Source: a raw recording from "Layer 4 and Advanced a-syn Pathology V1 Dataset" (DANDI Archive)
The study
Alpha-synuclein preformed fibrils, which seed Lewy-like aggregates, were injected into mouse primary visual cortex (V1), and neuronal calcium was imaged there in vivo months later. The collection follows layer 4 activity at 3-6 months and, in another mouse line, activity at an advanced stage.

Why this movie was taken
It is one recording of many, not chosen for its content and possibly uneventful. Live Scnn1a-Cre:GCaMP8s mouse 1158, V1, 3 months after injection; fibrils or control is not stated. The run is labelled DG, read as drifting gratings; stimulus times are not stored. Two-photon imaging of GCaMP8s, mainly in layer 4 excitatory neurons; it brightens when they fire and does not label aggregates. Left: fluorescence, fixed contrast. Right: same field, dF/F above each pixel's 30th percentile in this clip, black 0% to white +83%; fine speckle is noise, embossed edges are tissue motion. The clip covers 59.6 s of a longer run: 150 frames, 0.4 s apart, each averaging four raw frames taken at 10 Hz, so faster events are blurred. Frames were rigidly aligned, smoothed and downsized; bleaching was not corrected. Scale and depth are not given; orientation may be rotated or mirrored.

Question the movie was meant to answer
Which labelled cells, if any, change in fluorescence during the run, when, and are changes shared or independent between cells?

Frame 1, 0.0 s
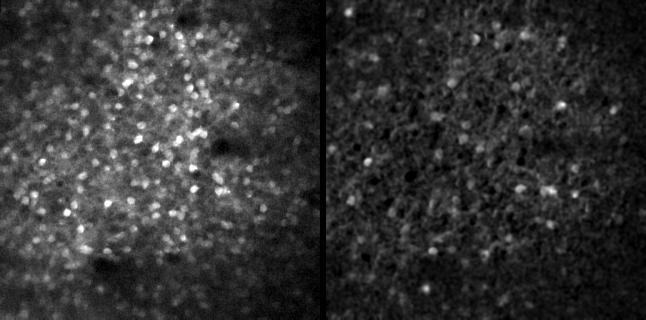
Layer 4 excitatory neurons in V1 are sitting in a sparse, mixed activity state, with a scattered minority raised in calcium while most stay near their own baselines. These cells are known to receive visual input from the thalamus, excite one another and pass the signal to layer 2/3. When they spike, calcium enters through voltage-gated channels and GCaMP8s brightens, so each soma reports its recent firing, here blurred over 0.4 s.

The labelled somata are small, round and densely packed, as expected for layer 4, amid a haze of neuropil and out-of-focus cells. The unlabelled dark gaps are probably blood vessels. Steady brightness mixes expression, focus and resting calcium, so the dF/F map is the better guide to activity: single somata and a small cluster stand out beside quiet neighbours. That scatter fits the salt-and-pepper tuning known in mouse V1, where adjacent cells can prefer different orientations, but spontaneous firing would look similar, and no stimulus time is known.

The experiment asks whether seeded alpha-synuclein, normally a presynaptic protein, alters this activity. Aggregates are invisible here and the treatment is unstated, so this frame cannot show pathology; later frames can test whether the cells fire together or independently.

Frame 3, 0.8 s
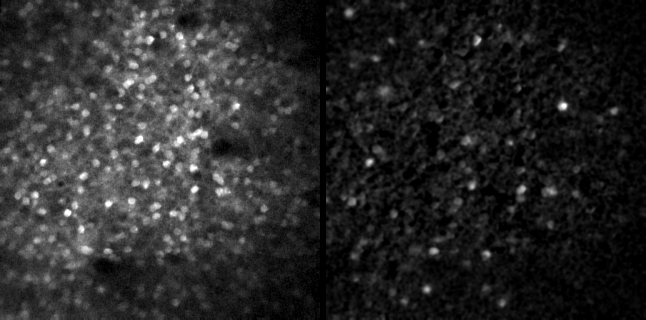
The layer 4 network's shared activity is subsiding while a few neurons stay active on their own schedules. The diffuse signal between the somata is raised at 0.4 s and drops by 0.8 s, from about 17% to 5% above baseline in the densely labelled region. The weakly labelled margins rise and fall by almost as much in raw fluorescence, so the change spans the whole field and only looks confined because the dF/F map mutes dim tissue. Neuropil mixes dendrites, local axons and out-of-focus cells, so this probably reflects a brief, weak co-activation ending, perhaps driven by the thalamus or by arousal. GCaMP8s is fast enough to follow such a fall, but slight tissue movement in depth could contribute.

Against that decline, one isolated soma brightens by 0.4 s and holds its signal, suggesting continued spiking. The small cluster fades, while at least two other somata become brighter by 0.8 s. The population therefore shows both a shared component and independent cell responses. Without stimulus times, neither can be tied to a grating.

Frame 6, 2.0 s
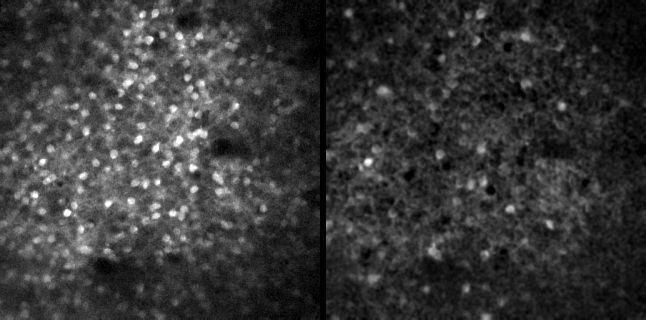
The layer 4 network goes quiet and then is abruptly re-engaged: the shared decline runs on through 1.6 s, and within the next 0.4 s the diffuse signal rises across the field, to about 14% above baseline in the dense region and by a similar fraction in the margins. The large vessel-like gap looks darker in the dF/F map, but that map mutes dim tissue, and the gap still brightens in raw fluorescence with scattered and out-of-focus light. It therefore cannot separate a GCaMP8s change from a field-wide change in brightness or focus. A plausible cause is a volley of thalamic and recurrent input, or an arousal-linked fluctuation, depolarising many dendrites and axons together.

Only some somata join strongly. Several brighten at 2.0 s, and one that had faded recovers. Others remain as dark, cell-sized spots near or below their own baselines, so widespread input need not drive every cell to fire. The isolated soma instead dims by 1.2 s and does not regain its peak, consistent with its burst ending and calcium being cleared. Common drive and cell-specific firing thus coexist, but one rise cannot establish a grating response.

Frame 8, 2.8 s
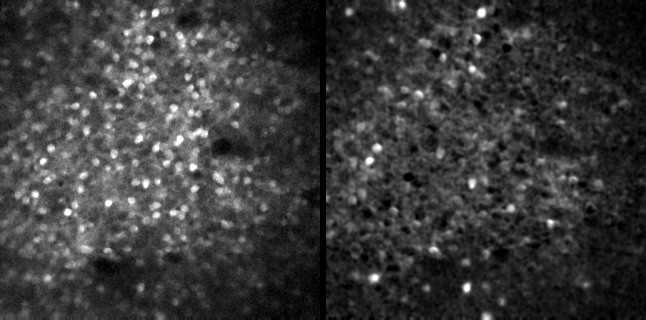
The layer 4 response moves from broad co-activation to a sparser, stronger set of firing cells. Diffuse dF/F climbs further to 2.4 s, then partly falls by 2.8 s, so the shared wave is brief. Several somata outlast it: two near one edge of the field brighten sharply at 2.4 s and stay high, as do two more in the weakly labelled margin. Sustained spiking or residual calcium after a burst could explain this.

Recruitment is staggered. Of two adjacent somata, one surges and holds while the other fades, and at least two other cells brighten clearly only at 2.8 s, as the diffuse signal falls. Other somata now sit darker than their baselines, heightening the contrast. Different tuning, with unlabelled inhibitory neurons restraining weakly driven cells, is a plausible cause. A grating onset could produce such a pattern, but so could spontaneous activity; slight tissue movement may add to the fine-textured changes.

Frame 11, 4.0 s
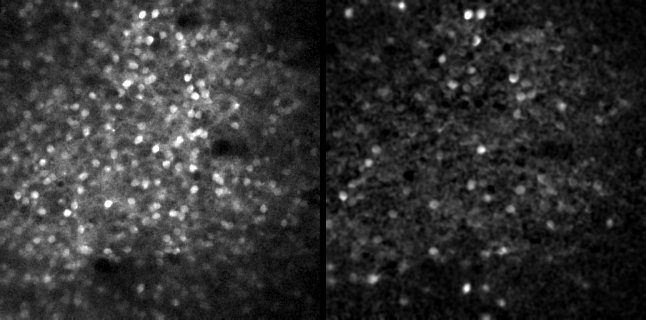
The layer 4 population hands over activity from one small group of neurons to another as the shared signal subsides. The paired somata near the field's edge fade through 4.0 s, probably as spiking slows and calcium is pumped out. Meanwhile, a soma deep in the labelled region rises by 3.2 s, peaks near 3.6 s and stays raised. A neighbour of an already active cell also joins by 3.2 s and strengthens, and a small group nearby is clearly raised by 3.6 s. One marginal soma stays bright throughout, so firing episodes differ in length as well as onset. Different tuning or local recurrent excitation could stagger them, with or without a grating.

Diffuse dF/F drops at 3.2 s, partly recovers at 3.6 s, then falls again, but embossed edges at 3.2 s reveal tissue movement, so that dip is not secure evidence of a network pause. Because many dark, cell-sized spots shift or vanish by 4.0 s, movement probably explains more of them than the inhibition I proposed earlier; one persists.

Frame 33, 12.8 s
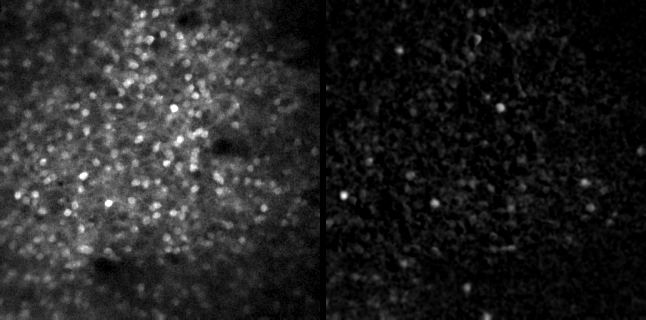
The layer 4 population goes through a last strong co-activation and then drops into a quieter state, carried by a few neurons in long, separate episodes. The diffuse signal climbs to about 23% above baseline at 4.8 s, the highest so far, with many somata raised, then falls back to baseline by 6.0-6.4 s. Only weaker shared rises follow, near 8, 10 and 12 s. Bleaching or slow focus drift may contribute to the lower level, but not to the opposing rises in single cells.

Most somata active at 4.0 s, including the bright one deep in the labelled region and the edge pair, are near baseline or weak by 12.8 s, though one marginal soma declines only gradually over about 10 s. One neuron in the dense region starts brightening by 9.2 s, is strong from 10.0 to 12.0 s and is fading at 12.8 s. GCaMP8s is known to report spikes much faster than this, so repeated spiking probably sustains it. A far-edge soma, already raised at 4.0 s, re-engages strongly by 10.4 s, and two marginal cells become clear around 11-12 s.

These episodes persist while the diffuse signal waxes and wanes, so they look largely cell-specific. Overlapping onsets could reflect shared tuning to a grating or spontaneous firing. Embossing at 10.4, 10.8 and 12.0 s makes the fainter changes unsafe.

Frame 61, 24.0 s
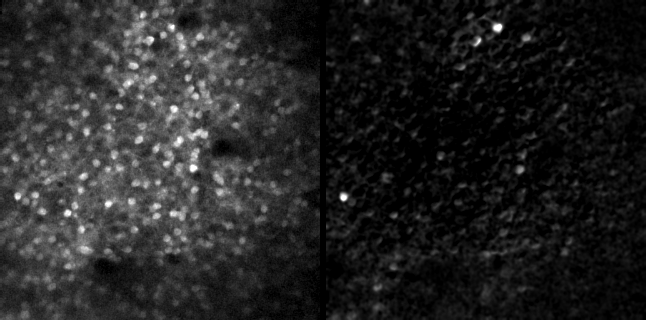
The layer 4 network swings repeatedly between shared lulls and rises, while very few of its neurons are strongly active and those few change. Diffuse signal sinks about 10% below baseline at 14.0-15.2 s, jumps to about 10% above it at 15.6-16.8 s, is low again at 17.2-19.2 s, rises at 19.6-20.4 s, then stays mostly low through 23.6 s. These recoveries make bleaching alone a poor explanation for the quiet state at 12.8 s, and the rises near 12, 16 and 20 s are about 4 s apart; a repeated stimulus, fluctuating input or arousal is plausible, with focus shifts contributing.

The dense-region neuron active at 12.8 s is now near baseline, as are most of the marginal cells. A soma beside the large vessel-like gap is instead strong from 19.6 to 22.0 s, then fades, so it outlasts the shared rise, probably through continued spiking. The far-edge soma, weak around 20 s, re-engages and brightens through 23.2-24.0 s as the other declines. Their opposing time courses argue for cell-specific drive.

At 24.0 s another soma brightens abruptly near a smaller dark gap. Its compact signal suggests firing, whereas the crescent on a neighbour is ambiguous because the surrounding embossing indicates tissue movement.

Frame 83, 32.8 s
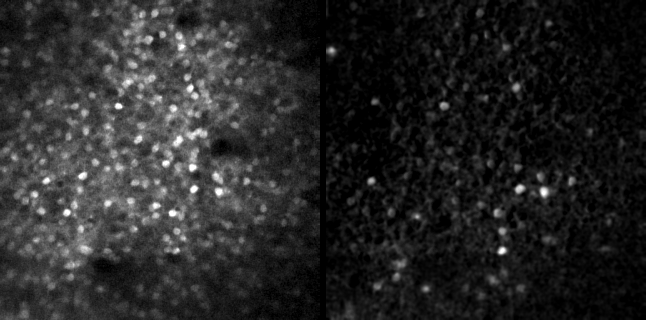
The layer 4 network keeps pulsing at about 4 s intervals while different local groups of neurons take turns. Diffuse signal peaks at 24.8, 28.0-29.2 and 32.4 s and is low at 26.0 and 30.4 s, extending the spacing of the earlier rises near 16 and 20 s. A repeated visual stimulus would pace activity this way, but so could a slow internal fluctuation, and focus shifts may deepen the lows.

At 24.8-25.2 s the soma near the smaller gap is joined by two others close by; it stays partly raised and is strong again at 28.8 and 29.6 s, which supports firing over movement. The far-edge soma active at 24.0 s falls quiet. By 30.8-31.2 s, close to a shared low, a soma beyond the large vessel-like gap and its neighbour rise together, as does another deeper in the labelled region. Most of this group outlasts the shared peak at 32.4 s. Overlapping input or recurrent excitation could link these cells.

A soma adjoining the deeper one instead follows the shared pulses, brightening near 24.8, 28 and 32 s and fading between. Common drive thus reaches some cells repeatedly while others fire in single longer episodes. Embossing at 28.8 and 32.4 s leaves faint changes uncertain.

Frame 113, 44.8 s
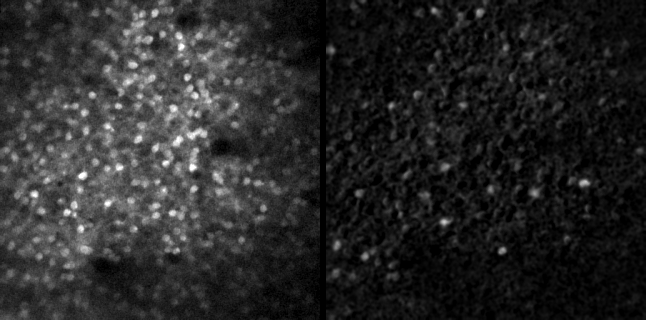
The layer 4 network continues its alternation of lulls and shared rises, now with very few strongly active cells until a new set joins. Diffuse signal is low at 34.4, 38.4 and 42.8 s, deepest at 38.4 s at about 10% below baseline, and recovers near 36, 39.2 and 44.4 s. These lows, like the rises, come about 4 s apart and occur with or without embossing, so sideways movement does not explain them, though focus may deepen some. A repeated stimulus, fluctuating common input or arousal is plausible.

Firing does not stop altogether. The strong pair from 32.8 s near the large vessel-like gap is near baseline by 40.8 s, but a soma beside the gap is strong at 36.4-37.6 s, surges again at 42.0-42.4 s and fades as the diffuse signal recovers, so its episodes fit the shared trend only loosely. The soma that had pulsed with the shared rises up to 32 s does so again near 36, 40 and 44.8 s, each time near or just after the shared peak. It is probably driven by the same recurring input.

With the last recovery, about ten scattered somata brighten, including two near the field's edge and one beyond the gap that becomes strong at 44.4 s. Shared drive may permit such firing, but a grating response cannot be assigned without stimulus times.

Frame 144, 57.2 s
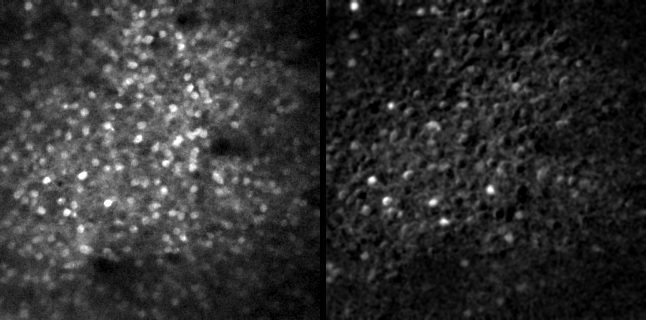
The layer 4 population builds to one of its most crowded spells of firing, then thins out and re-engages. The number of clearly raised somata climbs from about 5 at 45.6 s to 13-16 by 47-48 s and about 20 at 50.8-52.0 s, although the diffuse signal is only moderately raised, peaking at 49.6 s. Several cells hold for many seconds, which suggests sustained spiking and perhaps recurrent support. The focal plane or tissue shape also shifts at 48.4-52.4 s, most at 51.6 s, so cells that appear only then may have moved into focus; those already bright by 47.6 s are more secure.

The diffuse signal then dips below baseline at 52.8 s and most of the group fades by 54.4 s, yet a soma near the field's edge, bright since about 47 s, stays strong. In the dense region another is near baseline at 54.8 s, surges within 0.4 s, holds to 56.0 s, then declines. That fast rise and slower fall suggest a spike burst followed by calcium clearance.

Two members of the earlier group fade and return, the first by 56.0 s and the second by 56.8 s. A soma in the far corner strengthens too, as the diffuse signal climbs to about 14% above baseline. Recurring common input or local excitation could re-engage them. Heavy embossing from 56.0 s makes the crescent-shaped, partly filled outlines doubtful as activity, but not the field-wide rise.

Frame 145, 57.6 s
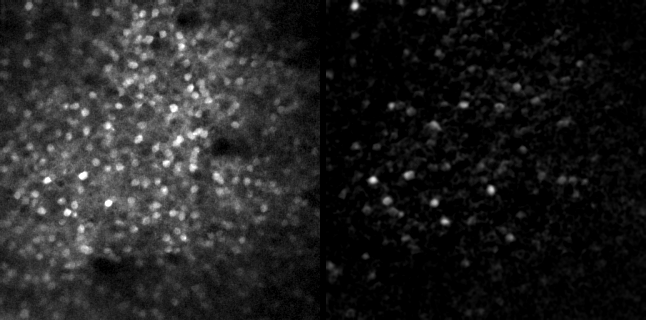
The layer 4 population drops back to a sparse state, in which a small set of neurons stays raised without a matching shared signal. Diffuse signal collapses within 0.4 s, from about 13% to 2% above baseline in the dense region, and falls in the weakly labelled margins too, while the embossing eases. A fall of this speed also ended earlier shared rises that had little embossing, so sideways movement is not needed to explain it; withdrawal of common input is plausible, and a small focus change could contribute.

The active neurons survive the change. The two somata that re-engaged by 56.8 s, the far-corner soma and several others in the dense region remain compact and bright, mostly somewhat weaker, so continued spiking or calcium still being cleared is more likely than movement. One soma fades more clearly, while another strengthens modestly: its crescent fills into a whole cell body that is also bright in raw fluorescence, so it probably is active. A second crescent keeps its partial outline and stays uncertain.

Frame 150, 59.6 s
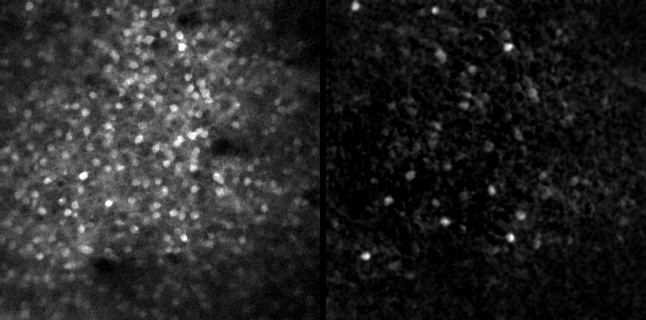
The layer 4 network passes through one of the deepest lulls of the clip and ends it handing activity to a partly different set of neurons. Diffuse signal sinks to its low at 58.4 s, about 12% below baseline and similar to the lull near 15 s, is still low at 58.8 s, then climbs back to about baseline by 59.2-59.6 s. Reduced common input is plausible; embossing at 59.2 s makes faint cell changes unsafe.

Several earlier active cells decline together into the lull. Two strong ones in the dense region are weak by 59.6 s even though the diffuse signal has partly recovered, which fits spiking ending and calcium clearing. Two others recover, and the far-corner soma stays raised throughout.

Two somata near the field's edge, almost at baseline at 58.4 s, are clear by 58.8 s, before the embossing and while the shared signal is still low, and strengthen afterwards. They probably fire independently of the shared rise. A soma near the smaller dark gap is still weak at 58.8 s and surges at 59.2 s, and others surge only at 59.6 s. Shared fluctuations and cell-specific episodes thus coexist to the last frame; neither can be assigned to gratings or alpha-synuclein.

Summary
Layer 4 excitatory neurons are known to combine thalamic input with recurrent excitation; spiking admits calcium and brightens GCaMP8s. Here a fluctuating shared signal accompanied sparse, changing activity in individual cells. The shared signal was highest in the first 6 s, peaking at 2.4 and 4.8 s (about 20-23% above baseline). It then rose and fell about every 4 s until roughly 45 s, with rises near 8, 12, 16, 20, 25, 28-29, 32, 36, 39 and 44 s and deep lows near 15, 18, 26, 30, 34, 38 and 43 s. Later it was less regular, with rises near 50 and 57 s and lows at 52.8 and 58.4 s. It changed in similar proportion across dense and weakly labelled tissue and did not follow sideways tissue displacement. Common input is likely, though focus changes may contribute.

Individual cells were most numerous at two times: some 15-20 were clearly raised at 2.4-5.6 s and about 20 at 49-52 s, against none to two for most of 14-23 s. Part of the later peak coincides with a shift of the image at 48.4-52.4 s, but many of its cells were bright before that. Some neurons ignored the shared trend: a far-edge cell strengthened at 23-24 s as that signal stayed low, and a cell beyond the large vessel-like gap began firing near the 30.4 s low. Episodes lasted from about 1 to more than 10 s, so repeated spiking, not calcium clearance alone, sustains the longer ones.

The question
The movie answers this partly. Many scattered layer 4 somata clearly change, with compact signals, separate onsets and, in some, matching raw brightening: examples are at 2.8, 10-12, 24, 31-33, 46-52, 55-57 and 59 s. Changes are both shared and independent. The diffuse signal rises and falls across the field, a few cells pulse with it, and others fire in their own longer episodes, some during lows. The independent component is the more secure cell by cell, because focus and out-of-focus light contaminate field-wide changes. A complete list of active cells needs traces with neuropil subtracted. Without stimulus times or treatment, the movie cannot identify which grating drives which cell, or any alpha-synuclein effect.

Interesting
1. *A 4 s rhythm that probably follows the stimulus.* The shared signal has a sharp component at one cycle per 4 s. The same component appears in three other grating-labelled recordings, one from this mouse and two from other mice, but not in two spontaneous recordings, one of them from this mouse. Gratings shown every 4 s would explain this, and in layer 2/3 of other mice moving gratings strongly modulate neuropil, more reliably than nearby somata (PMC5519560). I am fairly confident of the rhythm and moderately confident that the stimulus paces it; the schedule itself is not stored. Test: align to the stimulus log, with pupil, running and focus as controls.

2. *A neuron that pulses with the rhythm.* One soma deep in the labelled region brightens near 4.4, 16, 25, 28, 32, 36, 40 and 45 s, each time near or just after a shared rise, after neighbouring signal is subtracted. It may respond to most gratings; in other work about 90% of layer 4 neurons responded to gratings (PMC7092962). Out-of-focus light may add to it. Confidence is moderate. Test: average its raw 10 Hz trace over known trials and directions.

3. *A returning group of neurons.* Six somata raised at 44.4-45.2 s are raised again at 58.8-59.6 s, more than expected by chance among the candidate cells (p about 0.002), and several were also strong at 46-53 s. They may share tuning, recurrent connections or a focus shift. Confidence is low to moderate, since this overlap was chosen after the fact. Test: correlate cell traces over the full run against time-shuffled data.

4. *A lingering signal after a strong burst.* The cell beyond the gap drops sharply after 33 s, but a weak signal persists to about 35.2 s, displaced by part of a cell body. An adjoining soma had risen with it at 30.8 s, so that neighbour is the likelier source than slow clearance in the first cell. Test: unmix the two cells in the raw 10 Hz data.

